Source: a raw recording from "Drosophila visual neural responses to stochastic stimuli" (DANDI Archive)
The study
The authors imaged motion-detection neurons in the optic lobe of living fruit flies by two-photon microscopy during visual stimulation. They altered ion channel expression in single cell types to ask how input timing sets the speed tuning of motion detection. T4 (light edges) and T5 (dark edges) are direction-selective; T4 receives excitation from Mi1 and Tm3 and inhibition from Mi4 and the amacrine cell CT1.

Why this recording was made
It is one of many, not chosen for what it shows and possibly uneventful. This female carries RNAi against the calcium channel cacophony in CT1; other flies in the set are genetic controls. T4 and T5 express GCaMP6f, which brightens as calcium rises (930 nm excitation). Left: fluorescence at fixed contrast. Right: dF/F against each pixel's 25th percentile in the clip, black -40.2%, white +529.0%, dim pixels damped. The clip covers 0 to 59.69 s in 195 frames, each averaging 4 raw frames (first 780 of 12762), so fast changes are blurred. Times assume 13 Hz; the series header says 3 Hz, taken as an error. Data appear already motion-corrected, which can leave black margins and jumps; bleaching is uncorrected. Stripes or uniform flicker are probably stray stimulus light. The session included isolated bars, but stimulus identity and times in this clip are not stored. Scale is not recorded; the view may be rotated or mirrored.

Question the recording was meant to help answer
How do T4 and T5 respond to visual stimuli when cacophony is targeted in CT1, compared with controls?

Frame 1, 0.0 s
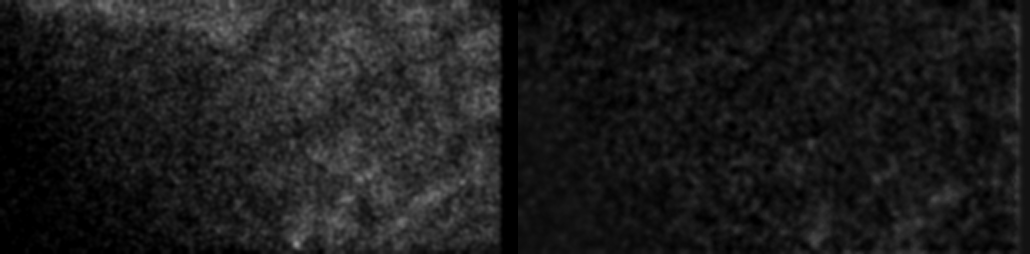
T4 and T5 neurons compute the direction of local motion in the fly's optic lobe. T4 dendrites in the medulla read light edges and T5 dendrites in the lobula read dark ones; from other work, both send axons to the lobula plate, where four layers each represent one direction. T4 compares Mi1 and Tm3 excitation with inhibition from Mi4 and CT1, so the relative timing of these inputs helps set the speed it prefers. CT1 also contacts T5 dendrites. Here RNAi targets cacophony, the presynaptic calcium channel that drives transmitter release, in CT1, so its inhibition is probably weakened, though this clip cannot measure the knockdown. The experiment asks whether T4/T5 calcium responses change as a result.

At this moment the population is near its resting calcium level. GCaMP6f gives a dim, diffuse haze with a few brighter spots and strands, as expected of densely packed fine neurites, probably axon terminals, though layers cannot be assigned. dF/F is low and patchy throughout, with only faint elevations among the brighter neurites, too weak to call a response. The slightly raised strip at the tissue margin probably reflects motion correction rather than calcium.

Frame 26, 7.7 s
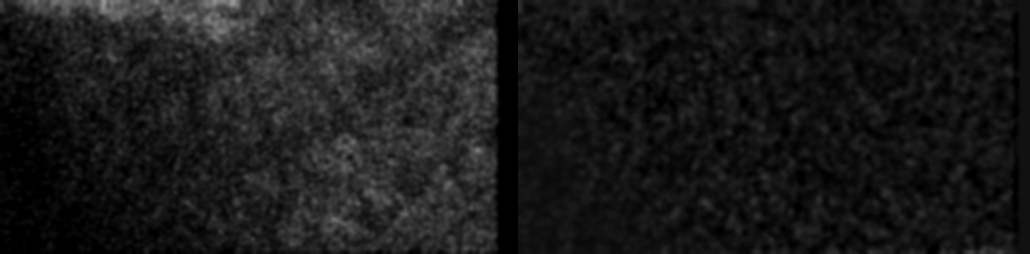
T4 and T5 neurons stay near their resting calcium level through most of these first 7.7 s, with no sustained rise in dF/F. At 0.3 to 0.6 s the side of the neuropil away from the dim flank is about a quarter brighter than it is later, and this has gone by 1.2 s, so a brief response at the start is possible. A faint patch among the neurites at 6.5 to 6.8 s is gone by 7.7 s and is too weak to call a response. Either no effective motion reached these cells' receptive fields, or any responses were too small or brief to survive averaging.

An oblique neurite, brightest at 0.3 s, fades by about 3.7 s and then returns only faintly, near 5.2 and 7.1 s. Because the tissue margin also shifts, the brain probably carries this process in and out of focus, which could account for part of the early brightness too, although falling calcium could contribute.

If CT1 inhibition is weakened, it has not produced obvious bursts of activity here. A steady rise in T4/T5 calcium could still be hidden, because dF/F is measured against each pixel's own baseline.

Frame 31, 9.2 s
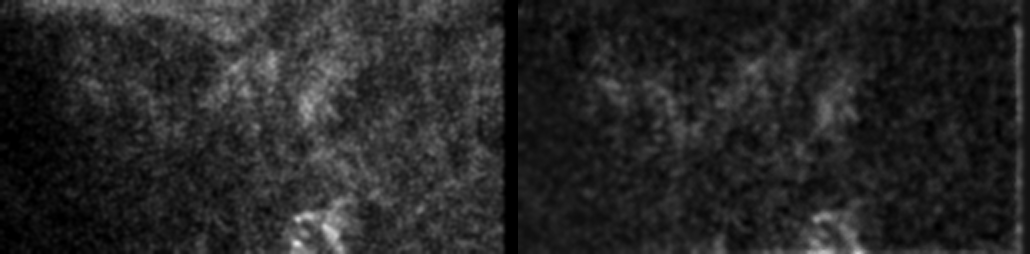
A subset of T4/T5 neurites now shows the clip's first clear rise in calcium. A small cluster at the edge of the imaged tissue begins to brighten at about 8.6 s and is strong by 8.9 s. Separate patches deeper in the neuropil and in the dim flank appear at 8.9 s and broaden by 9.2 s, while much of the remaining tissue stays near baseline.

A stimulus probably drives this. From about 8.0 s a uniform glow climbs under the whole image, by the same amount even where tissue is darkest, and it levels off by 9.2 s; it is probably stray light from a brightening screen, and the neurites follow within a second. Because distant sites start within about half a second of each other, something appearing or changing over much of the screen fits better than one edge sweeping across it. Net excitation depolarises some cells, voltage-gated channels admit calcium, and GCaMP6f brightens over a few hundred milliseconds. The tissue margin shifts slightly, so movement, perhaps in depth, may contribute, but the bright neighbouring band largely holds its place.

T4/T5 can apparently still be activated in this fly. Whether reduced CT1 inhibition changes the size or timing cannot be judged without controls.

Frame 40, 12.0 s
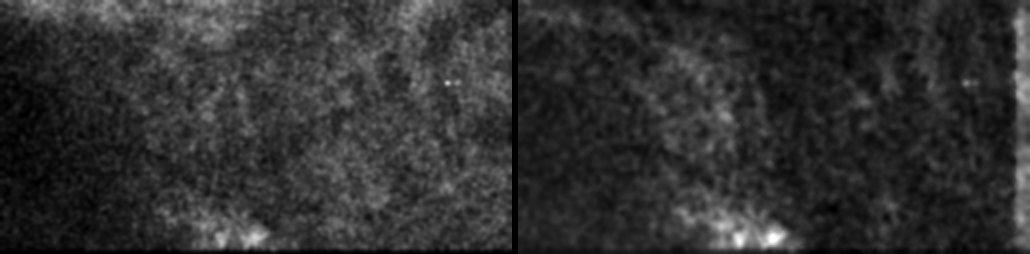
Calcium activity in T4/T5 neurites gives way from fixed sites to a travelling wave. The central cluster, already rising at 9.2 s, peaks around 9.8 to 10.2 s and loses more than half of its signal by 11.1 s. As it fades, a patch appears in the dim flank of the neuropil. By 11.7 s stronger patches lie nearer the centre, and by 12.0 s the active zone has shifted further the same way, brightest at the edge of the imaged tissue.

This progression probably reflects a moving stimulus crossing neighbouring receptive fields: the optic lobe is retinotopic, so motion across the eye becomes a travelling zone of depolarisation and calcium entry. The uniform background glow, steady from 9.2 to 10.5 s, climbs again between 10.8 and 11.7 s just as the flank lights up, so the screen was probably brightening; a light edge, which T4 would read, is the likeliest stimulus. The glow inflates dF/F in the dim flank by roughly a third, far less than the flank's peak. The tissue also moves near 12.0 s, but its margin shifts much less than the active zone; a depth change could still contribute.

The ordered spread argues against isolated spontaneous activity. It does not reveal direction selectivity or a CT1 knockdown effect.

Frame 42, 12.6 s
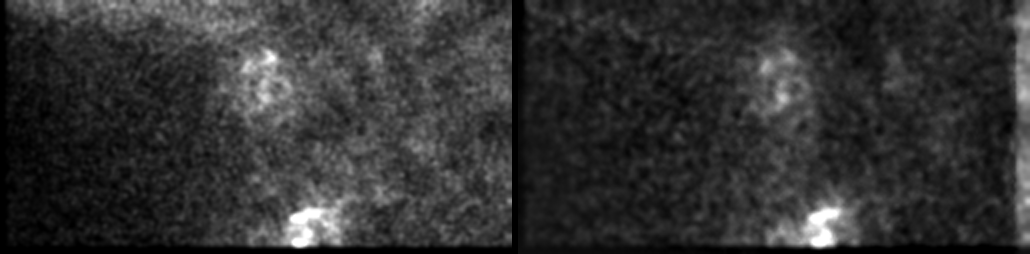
Two groups of T4/T5 neurites now carry the calcium wave together. The group at the edge of the imaged tissue brightens further, and a second, deeper in the neuropil, sharpens from diffuse haze at 12.0 s into a compact cluster by 12.6 s. Both active zones advance the same way by similar amounts, while the neurites behind them dim within about 0.3 to 0.6 s.

This is probably the same stimulus reaching successive retinotopic columns, read out in two parts of the neuropil that share a map. They could be different layers or neuropils, or different elevations along one edge. Neurites ahead depolarise and admit calcium as those behind lose drive and clear it.

The black margins shift far less than the active zones, and the edge cluster changes shape as it advances, so new neurites are probably being recruited. A depth change could still contribute, especially to the dimming of the trailing flank. Tight, travelling activity shows no obvious uncontrolled spread, but cannot reveal whether CT1 knockdown changed its timing.

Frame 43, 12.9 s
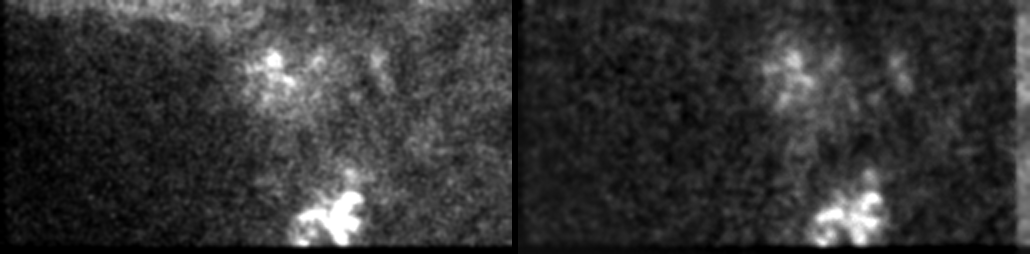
The edge group of T4/T5 neurites recruits new members faster than its first ones recover. The bright neurites from 12.6 s stay lit, and at least two strong lobes and a weaker spot join them on the leading side by 12.9 s. The active zone therefore widens forward into a branched cluster, too uneven for one rigid structure sliding through the plane. Each newly driven process probably admits calcium within a frame or two, while calcium clearance and GCaMP6f decay keep the earlier ones bright.

The deeper cluster moves forward only slightly and changes shape, while a separate small patch, barely visible at 12.6 s, strengthens well ahead of it. The two zones therefore no longer advance by similar amounts, as I described at 12.6 s. A shared stimulus is still plausible, but they may belong to different layers or parts of the map. Small motion or focus changes could explain the deeper reshaping, though less easily the new edge lobes.

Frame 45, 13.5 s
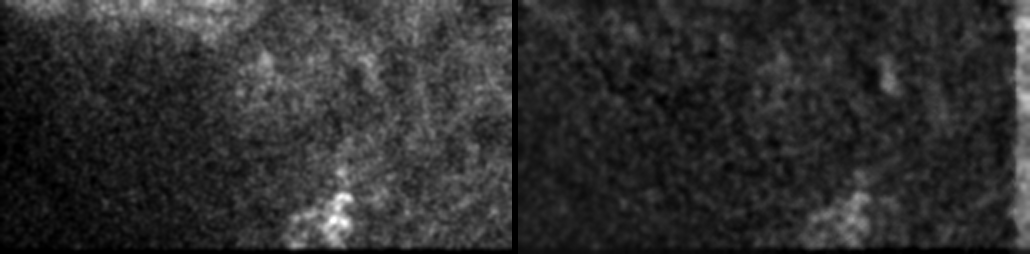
T4/T5 neurites now begin to recover, unevenly. The edge group loses more than half of its dF/F between 12.9 and 13.5 s but keeps its branched outline; its older, trailing lobes fall furthest, and the leading ones still stand well above baseline. The deeper cluster also falls by more than half. The stimulus edge has probably moved past these receptive fields, so most of the voltage-gated calcium entry stops, pumps and buffers clear the calcium, and GCaMP6f dims over a few hundred milliseconds.

No comparably strong group lights up ahead, so the wave pauses or passes through neurites that are sparse, unlabelled or poorly driven. The background glow stays at its raised level, so the screen is probably still bright and the stimulus has not simply switched off. The small patch ahead of the deeper cluster weakens at 13.2 s but is still raised at 13.5 s, perhaps because its input lasts longer.

Both groups shift slightly backward together, probably through tissue motion, and a focus change could exaggerate the dimming. The remaining signal in the leading lobes could be slow clearance or continuing drive, and without controls it cannot be tied to CT1 knockdown.

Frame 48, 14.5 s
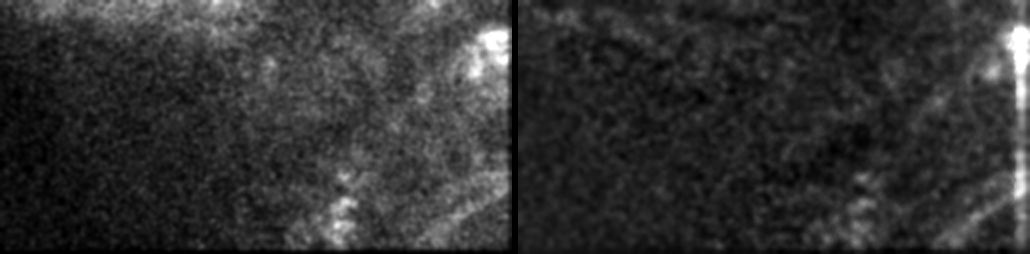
T4/T5 neurites from the earlier wave recover only partly, and a separate group becomes bright far from them. The edge group narrows to a beaded remnant still roughly twice its resting brightness, and the small patch that outlasted the deeper cluster fades almost completely by 14.5 s, as expected when drive ends and calcium is cleared. A lobed cluster at the side margin starts to brighten at 14.2 s and is strong by 14.5 s. It lies beyond that patch, along the earlier direction of travel, and at the pace of the 11.4 to 12.9 s front an edge would be due there at about this time. The same stimulus, still crossing the map, could therefore have reached these receptive fields.

Movement in depth is a serious alternative. An oblique neurite resembling the one that faded early in the clip returns from 13.8 s, before the cluster. The cluster is bright in raw fluorescence, but its dF/F at the margin is inflated by the unstable baseline there, so response size cannot be judged.

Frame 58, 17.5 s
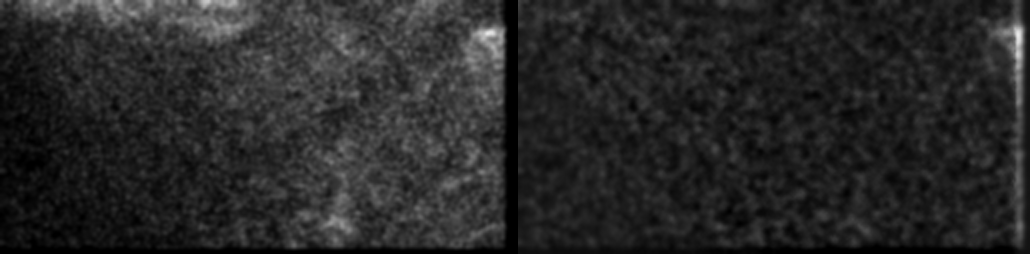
T4/T5 neurites return to a quiet state by 17.5 s, with no new group recruited, but this return is slower than the earlier recoveries. The beaded neurites left from the edge group stay raised until about 17.2 s, then fade into the background. The side-margin cluster stays bright for over a second and then dims gradually. The central and flank groups of the wave had faded within about a second.

Calcium clearance and GCaMP6f decay alone would probably not hold these signals up so long. The background glow stays at its raised level throughout, so the screen is probably still bright and could supply continuing drive. Slow movement through the focal plane is also possible: the oblique neurite fades by 15.4 s, and the tissue margin moves inward from 17.2 s as both groups reach their faintest. Movement probably explains part of the final loss, so these slow declines should not be read as prolonged responses caused by weakened CT1 inhibition.

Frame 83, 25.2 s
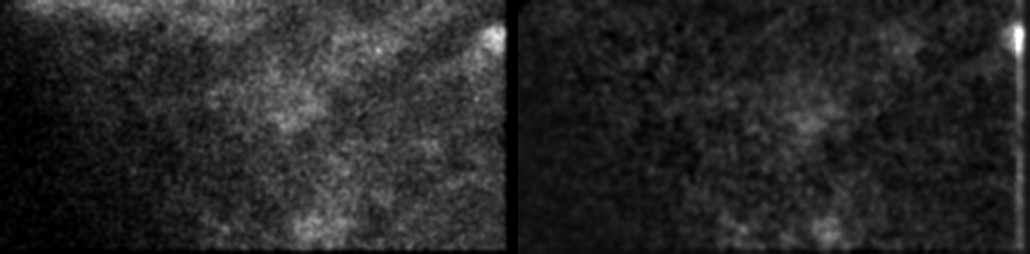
T4/T5 neurites pass from local activity into a second travelling wave. The edge group, faintly raised at 18.5 to 19.1 s, is bright again by 20.0 s in its old place, with paired lobes, and has nearly faded by 22.8 s. A curved process near the opposite border is active from 21.8 to 23.1 s. These sites hold their places, so local depolarisation and calcium entry are likely, perhaps from repeated or lasting input while the background glow, and probably the screen, stays bright.

The wave then starts in the dim flank, where weak patches appear from 23.1 s. A branched cluster is strong at the tissue edge nearer the centre by 24.3 s, and by 24.9 s an edge cluster and a deeper one are active together before weakening at 25.2 s. The front needs about 1.5 s from flank to centre, the same direction and pace as the wave at 11.4 to 12.9 s, but it is less than half as strong. The glow falls steadily as it passes, so the screen is probably darkening: a dark edge moving the same way would explain it, and T5 would be the expected reader, though the cells cannot be told apart here.

Movement may contribute, because the tissue margin shifts at 22.8 s and the side-margin cluster's strong dF/F at 25.2 s is again inflated there. None of this isolates a CT1 effect.

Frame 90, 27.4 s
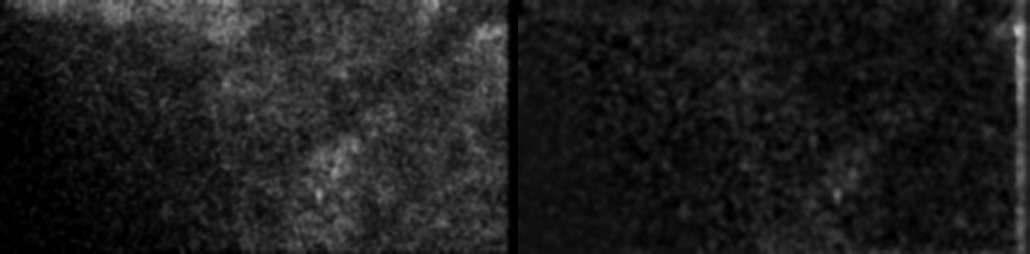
T4/T5 neurites settle back toward resting calcium after the second wave, and no new wave is launched. The diffuse central rise breaks into faint spots by 25.5 s. The patch at the nearby border gives way to a loose chain of small signals, clearest at 25.8 s and fading from 26.5 s. By 27.4 s only a weak residue remains near that site, where the neurites are visible in raw fluorescence but their dF/F is low, so they are mostly near baseline brightness. The background glow also reaches its floor by about 27 s, so the screen has probably gone dark again.

The side-margin cluster stays bright to about 26 s and is much dimmer by 26.5 s. The stimulus edge moving on, followed by calcium clearance, could explain this, but the tissue margin moves outward at 25.8 s and back by 26.5 s, and fine texture across the neuropil changes with it. Movement, probably partly in depth, may therefore explain much of both the chain's brief appearance and the cluster's drop. The return to quiet shows no lasting overactivity, but says nothing specific about CT1.

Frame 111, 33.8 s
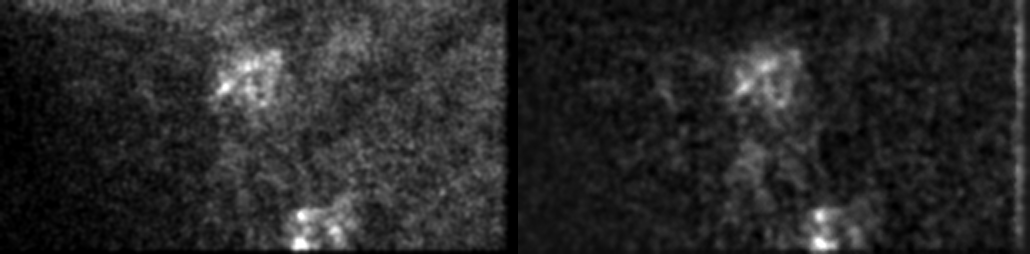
T4/T5 neurites rest, become active briefly at one site, rest again, and then two well-separated groups are strongly active by 33.8 s. The residue from 27.4 s fades after 28.3 s. A compact cluster in a diffuse halo, on the flank side of the centre, brightens from 29.5 s to about twice its resting level at 30.2 s and is gone by 31.1 s. The background glow is at its floor then, so no change in screen brightness accompanies it; spontaneous activity or a small, dim stimulus could be responsible.

Activity returns close to that site at 32.9 s, and by 33.5 s a thin strand links it to a new spot at the edge of the imaged tissue. By 33.8 s a bright lobed cluster lies along that edge, and a second cluster deeper in the neuropil, absent at 33.2 s, shows branching strands, with weaker patches between the two.

This joint activation resembles 12.6 s and probably reflects one visual stimulus driving several parts of the map, with depolarisation opening calcium channels; the glow also begins to climb. An oblique neurite and a side-margin spot that appear at 32.9 to 33.2 s show that focus changed just before, but both clusters are bright and the margin barely shifts, so calcium entry is likelier than sideways motion. T4/T5 remain responsive after quiet; no CT1 effect can be isolated.

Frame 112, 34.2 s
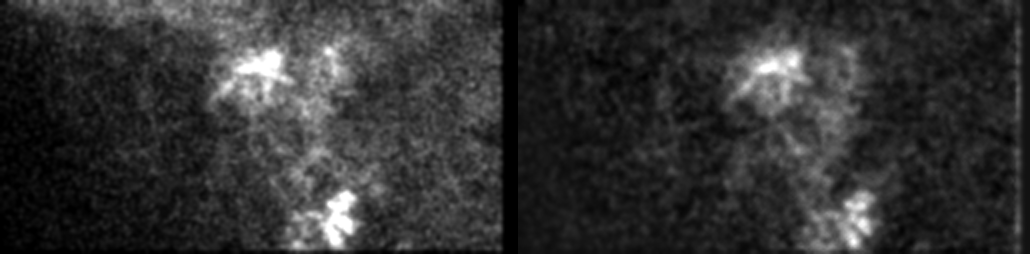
The calcium wave in T4/T5 neurites moves on within one averaged frame, recruiting processes on the side away from the dim flank. In the edge group, the brightest lobes at 33.8 s dim while neighbouring ones ahead become the strongest. In the deeper cluster, an oblique strand holds its place while its adjoining branches brighten and a new weaker patch appears ahead. The faint signals between the groups shift the same way, forming a loose band that nearly joins them.

One extended stimulus edge crossing the retinotopic map could do this, exciting a line of receptive fields together and then their neighbours. The strand that stays put and the nearly still margin argue against sideways tissue motion, although a small focus change could add brightness.

This short step runs the same way as the waves at 11.4 to 12.9 s and 23.7 to 25.2 s, but it starts near the centre and spans only a fraction of a second, so it cannot by itself establish the direction of travel. Neither direction selectivity nor a CT1 effect can be read from it.

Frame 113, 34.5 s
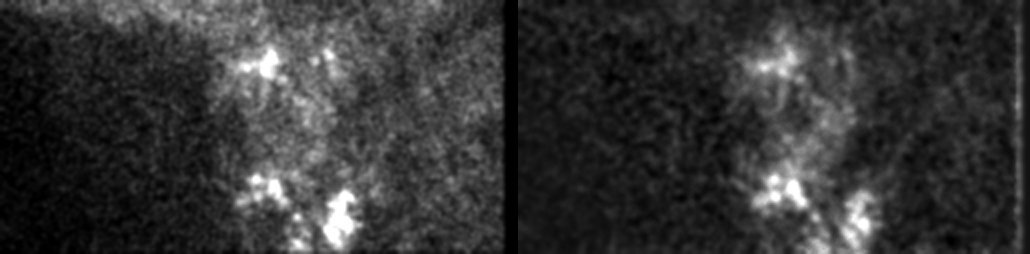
A new group of T4/T5 neurites becomes strongly active by 34.5 s, behind the travelling wave instead of ahead of it. Several rounded lobes, probably terminals or swellings along axons, brighten within one averaged frame on the dim-flank side of the edge group, where dF/F was low at 34.2 s. Meanwhile the deeper cluster loses its oblique strand and contracts to a compact core, as expected if drive there is ending and calcium is being cleared.

The edge lobes stay bright and in place, and the margin holds still, so sideways motion cannot explain the new group. A local focus change is possible, but fresh depolarisation and calcium entry are likelier.

One edge advancing in a single direction, my reading at 34.2 s, no longer accounts for everything. A second stimulus feature, such as a bar's trailing edge, or another layer with different tuning could be responsible. The clip cannot separate these, or attribute the pattern to CT1 knockdown.

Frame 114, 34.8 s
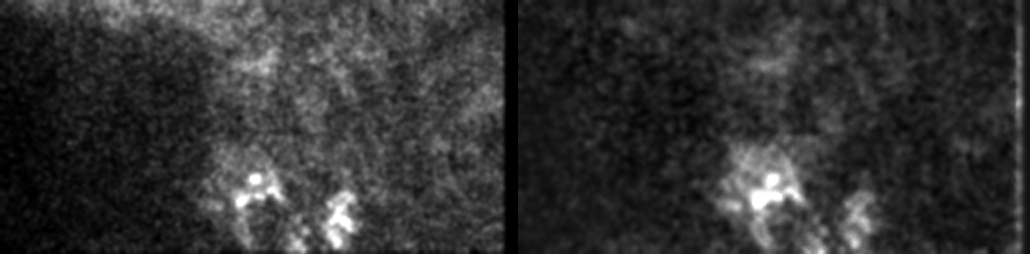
T4/T5 neurites on the dim-flank side of the edge group are recruited further toward that flank, while most of the earlier activity recovers. Two rounded lobes hold their places from 34.5 s. A weaker neighbour nearer the flank becomes one of the strongest signals and merges with the lower lobe, and the large lobe on the opposite side shrinks to a thin hook. A diffuse halo and a weak patch also appear on the flank side, perhaps fine branches too small to resolve. Fresh depolarisation and calcium entry probably explain this better than sideways motion, though a focus change could add to the halo.

The deeper cluster and the band linking it to the edge lose about half of their signal, and the leading edge lobes weaken, as expected when drive ends and calcium is cleared.

This local spread runs opposite to the 34.2 s step, supporting a second stimulus feature or differently tuned neurites. One interval cannot establish a direction, or a CT1 effect.

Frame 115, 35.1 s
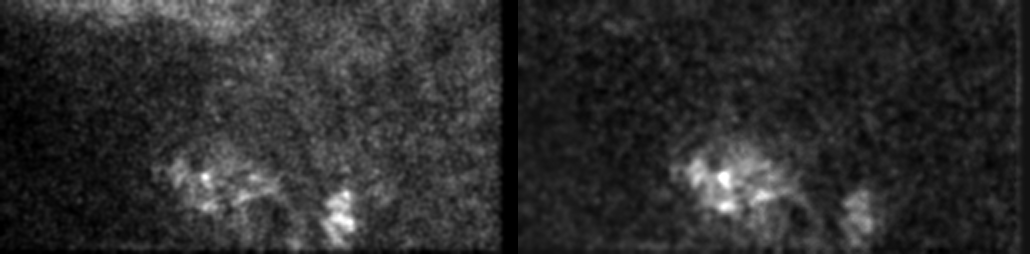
T4/T5 calcium activity moves further toward the dim flank, with new neurites there becoming active as those behind recover. The brightest lobes at 34.8 s dim within one averaged frame. Compact spots become strongest beyond them, where only weak patches lay before, and a less intense, speckled cluster trails back over the old site. The excitation has probably reached the next receptive fields, opening calcium channels there, while calcium is cleared behind.

The background glow jumps in this frame, as it did when the flank was first recruited near 11.4 s, so the screen is probably brightening while the wave crosses. The glow, not the neurites, makes the band at the opposite border look a little stronger. The margin shifts slightly, but sideways motion is too small to explain the advance, because the older edge lobes nearby stay put. A depth change may have sharpened the drop in the old lobes.

A second step the same way strengthens the opposite-going wave suggested at 34.8 s. A light edge crossing in the reverse direction to the first wave is the simplest reading, and it does not reveal a CT1 effect.

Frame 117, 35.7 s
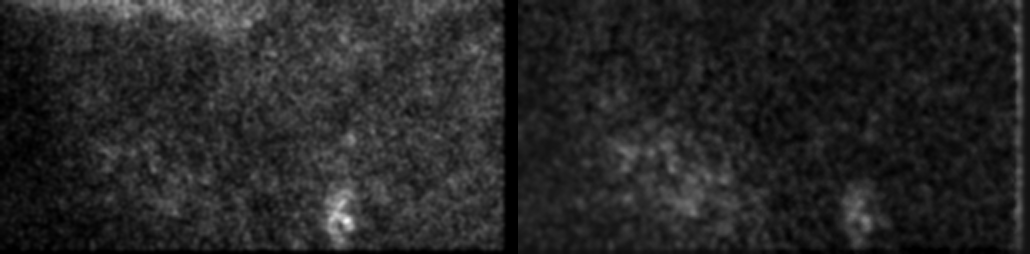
The T4/T5 wave reaches the dim flank and weakens there within 0.6 s. The compact spots that were strongest at 35.1 s dim sharply by 35.4 s, leaving an oblique chain whose flank end reaches into neuropil that was near baseline. By 35.7 s a low, speckled haze remains, extending a little further the same way. The stimulus has probably left the receptive fields behind, so calcium entry stops there and clearance takes over. The front looks faint partly because the flank is dim: measured against its own low baseline it is still strongly raised at 35.7 s, so sparse labelling may explain the weakness as well as weak drive. The uniform glow also lifts the flank slightly.

From 34.2 s the front has needed about 1.5 s to pass from centre to flank, the pace of both earlier waves but in the opposite direction. The older edge group holds its place at about twice its resting brightness. The margin shifts slightly, and a focus change could have steepened the main loss, though the persisting edge group argues against a wholesale loss of focus.

A third step confirms the opposite-going wave, but its quick end cannot be tied to CT1.

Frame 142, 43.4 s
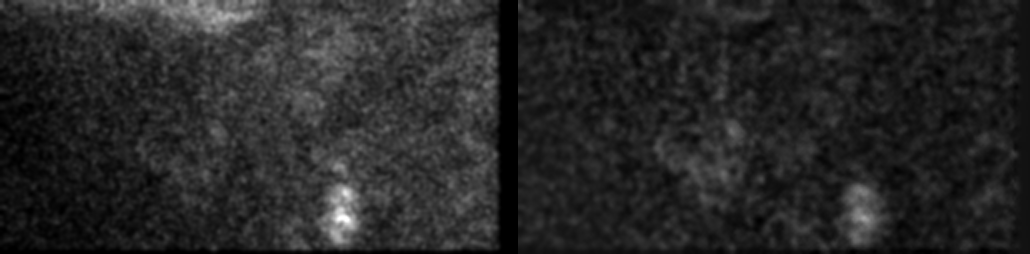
T4/T5 neurites switch between separate sites over these eight seconds, with no continuous wave visible. The dim-flank haze is gone by 36.9 s, and the edge group sinks near baseline by 38.2 s. From 37.2 s a compact cluster, with bright spots in a diffuse halo, is active near the opposite border. Its halo fades first, its spots persist at 39.4 s, and only traces remain at 40.9 s, as expected if drive ends and calcium clears. The edge group brightens again from 39.4 s, peaks at 40.0 to 40.3 s in the same place, and stays raised through 43.4 s, when a weak, diffuse rise also returns toward the dim flank.

Repeated or lasting local input probably holds the edge group up, since one brief event should decay sooner. The same group also stayed raised or relit at 13.5 to 17.2 s and 20.0 to 22.2 s; in all three spells the background glow, and so probably the screen, was at its bright level. That recurrence favours sustained drive to these neurites, perhaps a tonic response to light, but slow movement in depth could still contribute, as the margin keeps shifting. Neither the scattered timing nor the persistence can be assigned to CT1.

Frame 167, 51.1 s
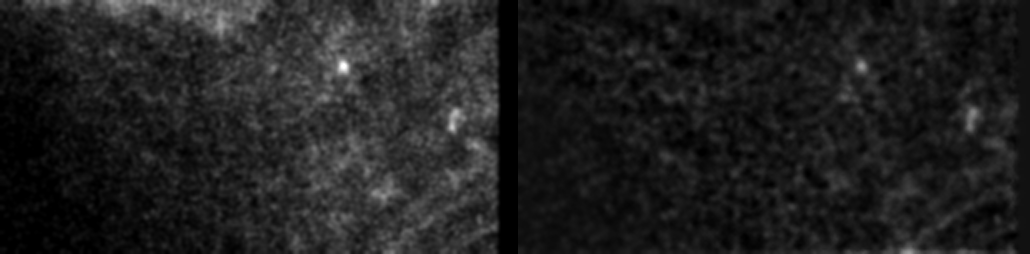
T4/T5 neurites carry another travelling wave, again toward the dim flank. First the weak rise seen at 43.4 s sharpens by 44.6 s into compact spots with a thin chain leading toward the tissue edge, and it is gone by 45.2 s. Then a rounded cluster near the side margin is strong at 45.5 to 45.8 s, and a tall beaded cluster lights up in the centre at 46.5 to 46.8 s as the side one fades. By 47.4 s a diffuse haze lies nearer the flank, and at 47.7 to 48.0 s branched strands in the flank itself are bright before dimming by 48.6 s.

The front needs about 1.5 s from centre to flank, like the 34.2 to 35.7 s wave, but now the background glow falls as it passes. A dark edge moving the same way is therefore likely, with T5 the expected reader. The central cluster lies between the edge and deep groups used by the earlier waves, so partly different neurites, perhaps another layer, respond. Margin shifts are far too small to explain the advance.

By 48.9 to 49.8 s the tissue is close to baseline. From 50.8 s a tiny spot and a short process light up, perhaps a few weakly driven terminals, but oblique strands appear with them, so a focus shift is a serious alternative. Nothing here isolates a CT1 effect.

